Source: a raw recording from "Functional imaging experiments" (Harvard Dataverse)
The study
27 tethered adult female Drosophila, inferred to be single- or group-housed, were imaged by two-photon microscopy in one mushroom body output neuron type (MBON03, MBON04 or MBON22). Each had five 5-minute trials, labelled alone, before, during, after-1h and after-2h; in some flies a freely moving second fly was introduced.

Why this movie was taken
It is one recording of many, from a single-housed fly never given a second fly (inferred from the label "iso-alone"). It is epoch 2 of 5 ("before"), about 7 min after epoch 1 began; epoch 1 is this fly's control. MBON04 (MBON-beta'2mp-bilateral) neurites express GCaMP6s and tdTomato. Three panels show one field: top, green, GCaMP6s (calcium); middle, GCaMP6s dF/F, black (0 or less) to pale yellow (3 or more), F0 being each pixel's 20th percentile; bottom, magenta, tdTomato, a calcium-insensitive structural marker. Single plane, 0.311 µm/pixel, orientation unknown; 300 frames, 1.00 s apart, each the mean of 8 raw frames. No timed stimulus; walking is not shown. Rigidly aligned on tdTomato and smoothed; exposed edges are filled by reflection. Focal drift, deformation and bleaching are uncorrected, so changes shared with tdTomato may not be calcium. The authors excluded the first minute because laser-scanning onset may affect fluorescence.

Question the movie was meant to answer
Does GCaMP6s signal in MBON04 neurites change over five minutes in a fly kept alone and, if so, where and when, and does tdTomato change with it?

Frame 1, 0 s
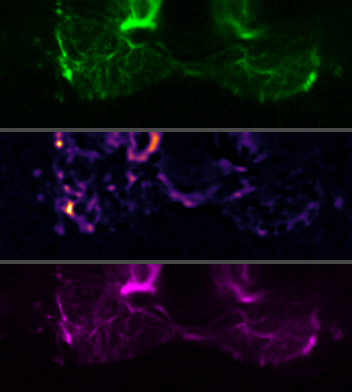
MBON04 is a mushroom body output neuron. From other work, such neurons collect Kenyon cell input in one lobe compartment, here β'2mp, where dopamine adjusts synapse strength, and pass a learned or state-dependent value signal to the surrounding protocerebrum. MBON04 is put in a glutamatergic cluster whose members drive avoidance when activated together; it was not tested alone there [PMC4273436]. Each cell has only sparse dendrites in β'2mp and sends dense axons to both hemispheres [PMC4273437]. In this plane its neurites form a branching arbor on each side of the brain, joined by a thin tract across the midline, with thick, strongly labelled processes beside the midline and dense patches at the lateral edges. Much of this is probably axon, though the frame itself cannot show it.

GCaMP6s brightens when calcium enters during activity, over roughly a second or more. With no timed stimulus, the recording probes spontaneous or behaviour-linked activity in a fly kept alone.

The neurites already sit above their own low baseline, but unevenly: one thick loop, the lateral arbor on that side and the midline tract are raised, while the opposite arbor is weaker. Genuine calcium is possible, yet the same neurites carry tdTomato, and raised strips lie against dark gaps, as a small shift in tissue position would produce. Laser onset could also contribute, so this first state is provisional.

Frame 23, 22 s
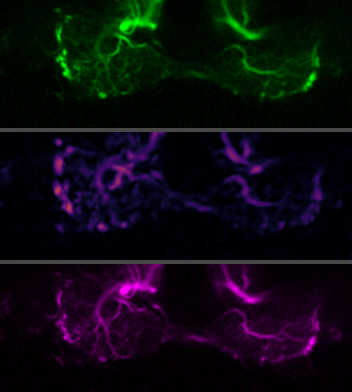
MBON04 starts with raised GCaMP6s that sinks within about 9 s, and the brain then shifts in depth by 22 s. In the fine branches of both arbors and the midline tract GCaMP6s is highest at 1 to 3 s, about 15% above what the same tissue depth gives at other times, and is at or below that level by 9 s, while tdTomato changes by only a few percent. Other recordings of this fly also begin high and fade, so laser onset, which could excite the fly or alter the sensor, is likelier than a chance burst.

For the first 18 s the arbor held nearly the same shape, apart from partial, reversible changes around 7 and 11 s. Within the next 4 s, a curved process and its descending branches came into view on the more strongly labelled side, and the main branch sharpened on the opposite side. tdTomato, which does not sense calcium, shows these same neurites appearing, so their raised dF/F largely reports membrane entering focus. The earlier hot spots in the loop and lateral arbor faded as this happened, which supports the positional explanation for much of the starting pattern.

The fly may have moved, since in tethered flies limb, proboscis or gut movements can displace the brain, but behaviour is not shown. A smaller calcium change could be hidden beneath the shift.

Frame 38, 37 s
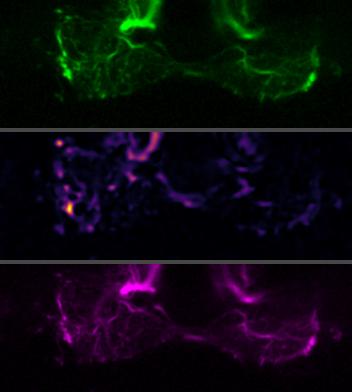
The brain appears to be moving back and forth in depth, so the shift at 22 s was a reversible excursion, not a lasting step. The curved process and its descending branches largely faded by 24 s, returned strongly at 30 s and faded again by 32 s, with tdTomato following each time. Neurites cannot grow and retract this fast, and a calcium transient would not make tdTomato-labelled branches appear. Intermittent body movement, perhaps of the proboscis or gut, probably tugs the brain, which then springs back.

By 37 s the MBON04 arbor again resembles its early state: dF/F is raised in the thick medial loop, the midline tract and a few lateral patches, while the opposite arbor's main branch is weaker and softer in both markers. One lateral patch rises gradually from 32 to 37 s, but tdTomato also strengthens there, so slow drift is likelier than local calcium entry. No independent MBON04 activity is evident yet, though a modest change could be masked.

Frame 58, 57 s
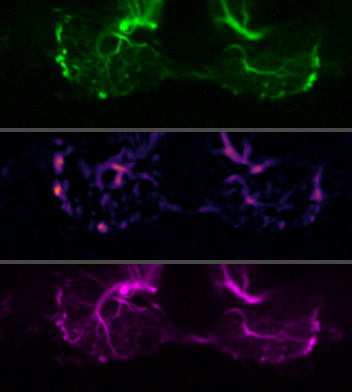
MBON04 shows no clear calcium transient here; instead the brain rests for about 17 s and then moves again. From 37 to 54 s the arbor keeps almost the same shape, and dF/F stays raised in the same medial loop, midline tract and lateral patches. With the tissue this still, a large, arbor-wide calcium rise lasting seconds should have stood out, so activity is probably steady or too small or brief to detect.

Between 54 and 57 s the curved process and its descending branch reappear, the opposite medial process and main branch sharpen, and the loop's dF/F falls. tdTomato changes with them on both sides, and the view resembles the earlier excursions, as if the brain were tugged toward the same displaced depth, probably by body movement.

The curved process is prominent in tdTomato but faint in GCaMP6s. Its resting calcium may be low, or the two markers may be unevenly expressed; this frame cannot separate these.

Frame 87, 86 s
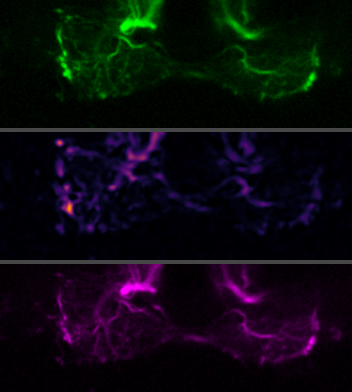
MBON04 probably fires here: calcium rises across both sides of the brain at 63 to 66 s while the tissue holds still. GCaMP6s climbs within about 2 s and is back down by 70 s, a time course that suits a short burst or brief synaptic drive. Against nearby moments with the same tdTomato view, the fine branches of both arbors gain about 24%, the midline tract a third, and the curved process and its descending branch 30 to 45%, whereas tdTomato gains only 2 to 6%. The lateral patches and thick medial processes change less, although the loop's brightest parts are too bright to judge. Each MBON04 sends axons to both hemispheres [PMC4273437], so a shared rise is what its firing should produce. The descending branch therefore carries working GCaMP6s and is probably faint at rest because its calcium is low, though uneven expression may add to this.

The brain otherwise keeps its displaced position from 57 to 81 s, much longer than before. This corrects my picture of brief tugs followed by spring-back: the tissue can rest at more than one depth, perhaps as the fly changes posture or muscle tone. After the transient, GCaMP6s sinks to its lowest at 76 to 80 s.

Between 81 and 86 s the curved process fades, finer descending branches appear, and the opposite medial process softens, all matched in tdTomato, so the shift of dF/F toward the thick medial process and a lower lateral patch is most simply membrane changing focus. The return toward the earlier depth is partial.

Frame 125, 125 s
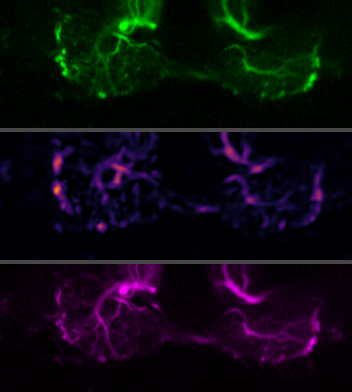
The brain drifts slowly, then swings back towards the displaced depth, while MBON04 calcium makes a modest rise and fall on both sides. From 86 to 106 s the curved process dims in tdTomato while dF/F builds in two small lateral patches, and from 112 s this reverses until the curved process and its long descending branch are strong again at 125 s. The lateral patches peak when the curved process is faintest, in both markers, so their gradual rise and fall tracks membrane passing through focus rather than local calcium entry. The continued drift supports an incomplete shift at 86 s.

On top of this drift, GCaMP6s in the fine branches and midline tract stands about 8 to 10% above other moments at the same depth near 97 to 99 s, then falls to about 10% below by 103 to 105 s and recovers by 109 s, with tdTomato moving only 2 to 3%. This is smaller than the event at 64 s, but its presence in both arbors and the tract favours a real dip in shared activity; a small focus effect remains possible.

At 125 s dF/F is raised in the curved process, its neighbouring branch, the opposite medial process and a bead at the arbor's lower edge, all of which brighten similarly in tdTomato. The curved process remains relatively weak in GCaMP6s.

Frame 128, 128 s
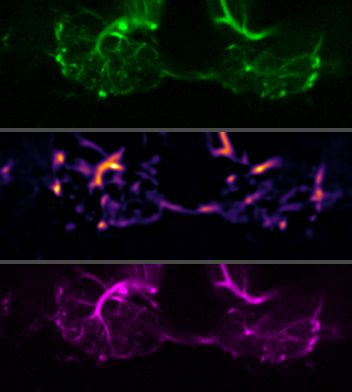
The brain is moving on to a level of the MBON04 arbor not clearly seen in the earlier excursions, and displacement accounts for nearly all of the change in GCaMP6s. The movement builds through 126 and 127 s and is largest by 128 s. The curved process thickens, side branches appear from it toward the lateral edge, and the midline tract sharpens into a continuous strand, while the opposite main branch breaks into fragments. tdTomato shows the same rearrangement, so displacement or tilt, probably from body movement, explains it.

The opposite medial process and the lower-edge bead have brightened by 126 s, but tdTomato brightens there by almost the same fraction, and the thick medial loop dims in both markers, so no shared calcium rise is needed. The curved process's upper arc becomes strong in GCaMP6s yet gains even more in tdTomato, roughly 2.3-fold against 1.9-fold. Its membrane has come into focus without losing its relative GCaMP6s faintness, and its descending branch dims in both markers.

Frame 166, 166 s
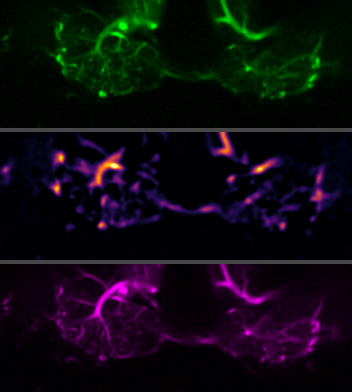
MBON04 calcium probably rises twice here on both sides of the brain, while the tissue rests near the depth reached at 128 s. The first rise is broad: GCaMP6s in the fine branches of both arbors and the midline tract starts up around 134 s, stands 10 to 15% above other moments at the same depth near 141 s, and is back by about 148 s. The second is sharper, climbing within about 2 s to 5 to 14% at 159 to 161 s and gone by 164 s, with 15 to 20% in the descending branch. tdTomato changes by only 1 to 3% through both. Such slow and brief rises suggest drive that waxes for some seconds as well as short bursts, with no known trigger.

The curved process's upper arc, brightest near 141 and 160 s, shares these events, although slight rocking in depth, with dips near 130, 156 and 163 s, adds to its swings.

Otherwise the curved process, its side branches, the midline tract and the opposite medial process keep nearly the same form in both markers for about 38 s. This looks like another resting position, which the fly probably holds through a steady posture or muscle tone. dF/F that stays raised in these neurites and in the lower-edge bead is mostly membrane remaining in focus, and no sustained calcium change is evident.

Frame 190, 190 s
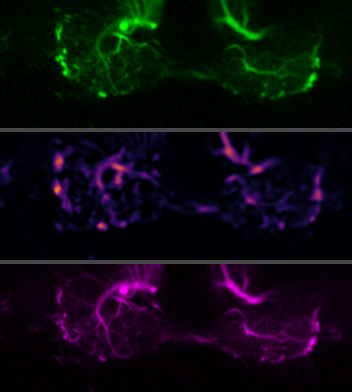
MBON04 calcium probably sinks, then rises again on both sides of the brain, while the tissue drifts and jerks. From 172 to 179 s GCaMP6s in both arbors lies about 10% below other moments at the same depth. By 182 s it has jumped, by about a quarter in the fine branches on the curved-process side and a tenth in the opposite arbor, although tdTomato hardly changes between 179 and 182 s. The descending branch brightens by half, with about a fifth more tdTomato. After a dip near 187 s GCaMP6s climbs again to 190 s. Fluctuating activity explains this better than depth, since both arbors change together against nearly steady tdTomato.

The brain's own movement is separate. Toward 174 s the curved process and midline tract ebb in both markers; by 178 s the displaced depth has returned, thickening the curved process and breaking up the opposite main branch in tdTomato. The view lurches briefly at 180 s and drifts back by 190 s, where the branch has rejoined. The high dF/F at 178 s is therefore membrane in focus and coincides with low calcium. Probably a body movement tugs the brain and the tissue relaxes elastically.

By 190 s the descending branch is clearer in GCaMP6s, although tdTomato there is not stronger, which fits the calcium rise.

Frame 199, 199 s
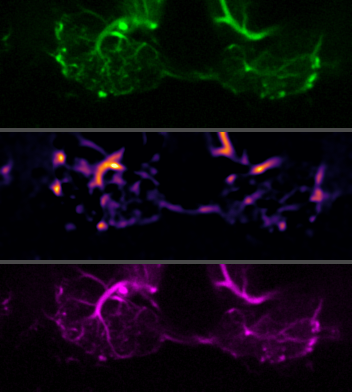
MBON04 calcium peaks across both arbors at 191 to 192 s and has subsided by 196 s, before the brain completes its move back toward the displaced depth of 128 and 178 s. GCaMP6s in the fine branches reaches about 10% above other moments at the same depth, and in the midline tract about 15%. In the opposite arbor it then falls by about an eighth to 199 s while tdTomato there stays level, so a fall in activity is likelier than movement.

The pull comes in steps: the curved process's upper arc gains dF/F until 195 s, drops at 196 s, then rises most between 197 and 199 s, each time with tdTomato. By then tdTomato shows the curved process thicker, with side branches toward the lateral edge, the midline tract continuous and the opposite main branch broken up. These late gains are focus, probably from repeated body tugs; the lower-edge bead barely changes.

The descending branch loses about a fifth of its GCaMP6s between 191 and 199 s, against an eighth of its tdTomato. Its fading is thus partly depth and partly the calcium fall, and its low GCaMP6s at this depth also fits low resting calcium.

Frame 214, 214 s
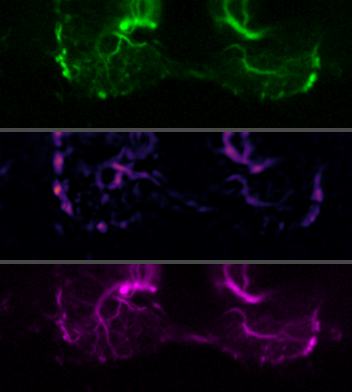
The brain holds the displaced depth for about 12 s, then leaves it within 3 s, and MBON04 gives only a hint of calcium change. dF/F in the curved process and midline tract dips at 201 s and recovers to its highest level at 211 s, while tdTomato shows the curved process softening and thickening in step, so these swings are mostly small depth changes. At 203 to 205 s, however, the fine branches and descending branch on the curved-process side brighten by about 10% more than depth predicts, with the opposite arbor up by only 2 to 3%. A small, local calcium rise is possible.

By 214 s dF/F has fallen across most of the arbor, as it might if activity stopped, but tdTomato shows different membrane in focus: the curved process thins, fine branches appear beneath it, the midline tract fades and the opposite main branch becomes continuous. The lower-edge bead dims in both markers, and lateral patches stay raised, as they did when the curved process faded around 106 s. A coincident calcium fall cannot be excluded.

This return is too quick to fit the slow elastic relaxation I proposed at 190 s; a released posture or an opposing tug is likelier here.

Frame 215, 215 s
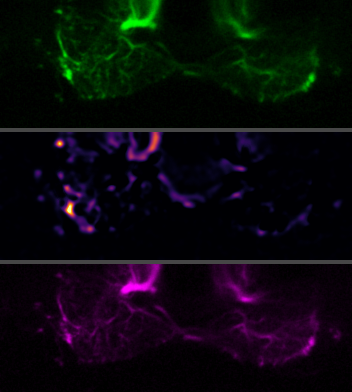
The brain is thrown in a single second back to the level it held at the start of the recording, so this is abrupt tissue displacement rather than a burst of firing. The curved process and its long descending branch, strong in tdTomato at 214 s, are gone by 215 s, replaced by a mesh of fine branches. The medial process becomes a thick U, the opposite medial process blurs, its main branch fragments, and the lower-edge bead disappears. tdTomato shows the same replacement on both sides, and its pattern is almost identical to that near 17 s, with the same loop, lateral patch and isolated spot raised in dF/F.

The highest dF/F, in the lateral patch and the isolated spot above it, coincides with tdTomato-labelled membrane. Those pixels probably have low baselines because they hold bright neurite only at this depth, so its arrival inflates dF/F; a local calcium rise could be hidden there.

The movement begun before 214 s therefore passed through the intermediate depths and ended at the brain's earlier resting place, as the release of a held posture might cause.

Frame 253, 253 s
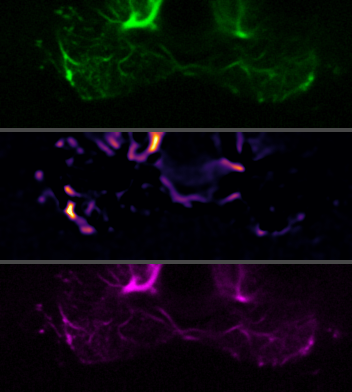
MBON04 calcium probably fluctuates on both sides of the brain while the tissue switches between the depth of 215 s and a neighbouring one. Between 216 and 225 s GCaMP6s falls by 14 to 19% in the fine branches of the two arbors and by about 20% in the midline tract, while tdTomato there falls only 1 to 4%. It recovers by 229 s, dips again near 233 to 234 s and returns at 240 to 241 s. A fall of this size with the view so nearly unchanged points to waning activity, although small depth wobbles run through this stretch and may shape the later swings. Bleaching is an unlikely cause because the signal comes back.

The mesh of fine branches and the thick U-shaped medial process persist with only slight changes to 228 s. The arbor shifts by 234 s, is back by 240 s, and shifts again by 247 s, where it stays to 253 s, probably as the fly alternates between postures. This neighbouring level was not reached earlier.

There, dF/F climbs in the U's inner limb and the opposite medial process but falls in the isolated spot, and tdTomato remodels too: side branches extend from the medial process, the opposite one narrows to a shaft with a compact foot, and the mesh thins. Those gains are therefore mostly focus. The lateral patch stays high throughout, which fits lasting membrane in focus better than a brief calcium transient.

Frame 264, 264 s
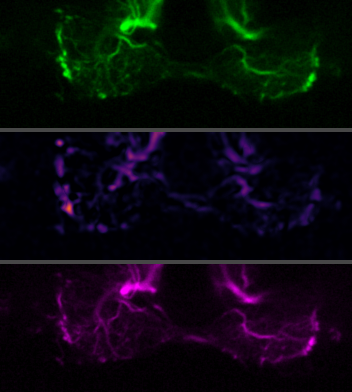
The brain rests at the neighbouring depth until about 260 s, begins to slip by 262 s, then moves sharply by 264 s, and MBON04 shows no calcium event that can be cleanly separated from this. While the tissue is still, dF/F stays nearly constant in the medial limb, opposite medial process, midline tract and lateral patch, so no strong transient occurs there. As the slip begins, at 260 to 261 s, GCaMP6s in the opposite arbor and midline tract rises by 10 to 20%, but tdTomato rises about 5% too, so a small calcium rise is only possible.

By 264 s tdTomato again shows the curved process with its long descending branches, the opposite main branch as a continuous strand and a thick opposite medial process. The arbor has therefore probably been released toward the depths seen before 215 s. The dF/F peaks collapse into weak, widespread signal, but this need not mean falling activity: raw GCaMP6s brightens in several branches on both sides, and pixels that often held these neurites have higher baselines.

The curved process and descending branches are again fainter in GCaMP6s than in tdTomato, while a short neighbouring branch is bright in GCaMP6s. Since the descending branch brightened strongly in the transient at 64 s, low resting calcium is a good explanation, though unequal marker ratios may add to it.

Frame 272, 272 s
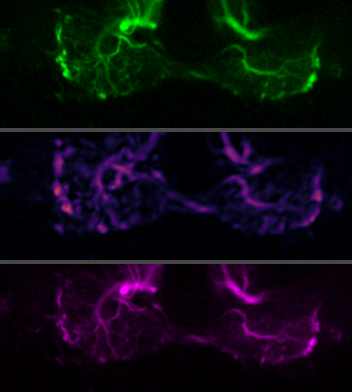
MBON04 probably raises its calcium here on both sides of the brain, in an event as large as the one at 64 s, although the brain also moves a little. dF/F first ebbs to 268 s as tdTomato softens along the curved process, fitting a small depth drift. It recovers at 269 s, then rises fastest by 271 s and holds at 272 s in the curved process, midline tract, lower-edge bead and both lateral edges. At 272 s the fine branches of both arbors stand about 22% above other moments at the same depth and the midline tract about 30%, with tdTomato up by about 6%.

tdTomato also sharpens the curved process's upper arc, so displacement contributes there. But the midline tract and opposite main branch gain far more in GCaMP6s than in tdTomato, as a calcium rise carried by axons to both sides would produce. Against a uniform rise, dF/F falls in the upright medial process and slightly in the brightest lateral spot, probably through a focus change.

The descending branches, faint in GCaMP6s at 264 s, are now clear, gaining more than twice as much in GCaMP6s as in tdTomato, which again favours low resting calcium. Whether the signal decays with tdTomato steady would help test this.

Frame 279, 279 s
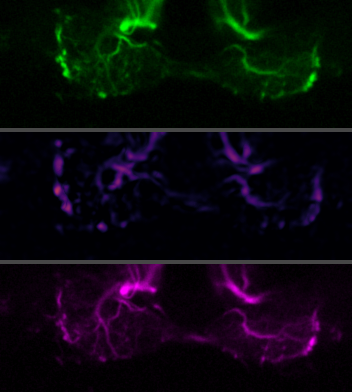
MBON04 calcium probably falls here across both sides of the brain, completing the rise that began around 269 s. This is the test I proposed at 272 s: tdTomato keeps nearly the same curved process, descending branches, midline tract and opposite main branch, yet GCaMP6s fades in all of them. dF/F drops gradually to 275 s and is low by 279 s in the fine branches and midline tract. With the tissue almost still, movement is a weak explanation, though a small focus difference between markers remains possible.

Over about 7 s the fall is slower than GCaMP6s typically decays after a brief burst, so firing or synaptic drive probably tapered off. The thick medial processes, lateral patches and lower-edge bead fade less. Thin neurites may show larger calcium swings because they have more membrane per volume.

The descending branches dim again beside steady tdTomato, favouring low resting calcium, so their disappearance at 199 s may have included a real calcium fall. Any behavioural trigger is unknown.

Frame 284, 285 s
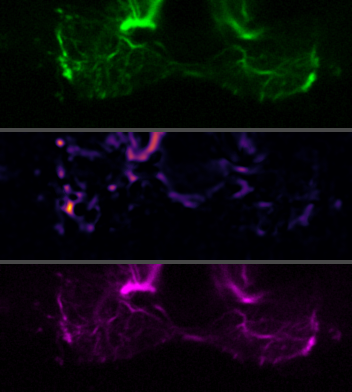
The brain slides toward the depth it reached at 215 s, this time over several seconds, while MBON04 calcium, low since 279 s, recovers partway. The change in view is slight to 281 s, quickest from 283 to 284 s, and has nearly stopped by 285 s. In tdTomato the curved process and its long descending branches dissolve into a mesh of fine branches, the opposite medial process blurs and its main branch becomes patchy.

dF/F rises in the thick U-shaped medial process, the lateral patch and the isolated spot above it, the same places raised at 215 s, while the lower-edge bead is lost. That recurrence favours position over renewed firing there, though a coincident local calcium rise remains possible.

Until 281 s the fine branches of both arbors stay about 12% dimmer in GCaMP6s than at other moments with the same tdTomato view, so the fade to 279 s was mainly a calcium fall and not drift. By 283 to 285 s they are within about 10% of the level expected for the depth. The low phase therefore lasted only a few seconds, as when activity pauses after a burst.

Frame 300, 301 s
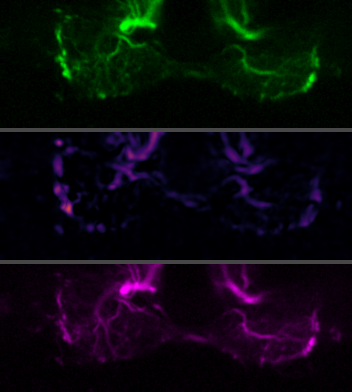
MBON04 probably has a brief calcium rise on both sides of the brain near 288 s, while the tissue rocks in depth. GCaMP6s climbs from 286 s to about 14% above other moments at the same depth in the fine branches of both arbors, and about 20% in the midline tract, then subsides by 291 to 292 s, a time course GCaMP6s could follow after a short burst. tdTomato shows a small drift toward the curved process at 288 s, but an almost identical view at 298 s lacks the widespread fine-branch signal, so position alone is a weaker explanation. A small focus difference remains possible.

The lateral patch, isolated spot and U-shaped process instead peak near 293 s, at the displaced depth, then dim as the brain returns. By 301 s the curved process, descending branches and continuous opposite main branch are back in tdTomato, with GCaMP6s low. The descending branches remain weak, again fitting low resting calcium, though unequal expression is not excluded.

Movement makes the largest dF/F changes in this recording, but beneath it MBON04 shows repeated shared rises, clearest at 64–69 and 269–275 s and smaller near 141, 160, 182, 191 and 288 s; their trigger is unknown.

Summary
From other work, MBON04 has sparse dendrites in β'2mp, where dopamine tunes Kenyon cell synapses, and sends dense axons to both hemispheres [PMC4273437]. Here its bilateral arbor showed large tissue movements with smaller, repeated calcium changes beneath them. The brain left its starting depth reversibly at 22 and 30 s, held a displaced depth from 57 to 81 s, went further at 128 s and stayed at or near that level until about 211 s, then sprang back to its starting depth at 215 s. It alternated with a neighbouring depth until about 260 s and ended at an intermediate one. Body movement probably drove this, but behaviour is not shown. tdTomato followed all of these shifts, since displacement swaps the membrane in focus. Compared at the same depth, GCaMP6s rose by 20 to 25% in the fine branches of both arbors at 64–69 and 269–275 s, and by roughly 5 to 15% near 141, 160, 182, 191 and 288 s, with dips near 104, 176, 225 and 280 s.

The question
GCaMP6s does change. The largest dF/F changes are shared with tdTomato, as at 128, 199, 215 and 264 s, and cannot be read as calcium. But both arbors and the midline tract also rise and fall together within seconds while tdTomato at the same depth changes by a few percent. The clearest case is 64–69 s, when the tissue was still; 269–275 s is as large but includes a little movement. Both GCaMP6s and, less so, tdTomato waver around these times, so small events are less certain. GCaMP6s also starts high and sinks by about 9 s, as in other recordings of this fly, probably from laser onset. No sustained change is evident: at matched depths late GCaMP6s is within a few percent of its early level, while tdTomato is about 7% lower, probably from bleaching.

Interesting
1. The brain repeatedly returns to a few depths and rests there for seconds to tens of seconds. The fly may switch between postures or abdominal states. I am confident of the recurrence, not the cause. Filming the body and proboscis during fast volumetric imaging would test it.

2. The descending branches are strong in tdTomato but weak in GCaMP6s at rest, yet gain 40 to 45% at 65 and 272 s. Low resting calcium is therefore likely, though they may also belong to a cell with less GCaMP6s. Single-cell labelling and a saturating-calcium calibration would separate these.

3. Both arbors brighten together. Axons of each cell reaching both sides could explain this without separate coordination, though shared input to the two cells could add to it. The rises show no consistent timing with brain displacement. My confidence is high for 64–69 s, moderate for the smaller events. Motion-corrected volumetric ratio imaging of one labelled cell, with behaviour recorded, would test it.

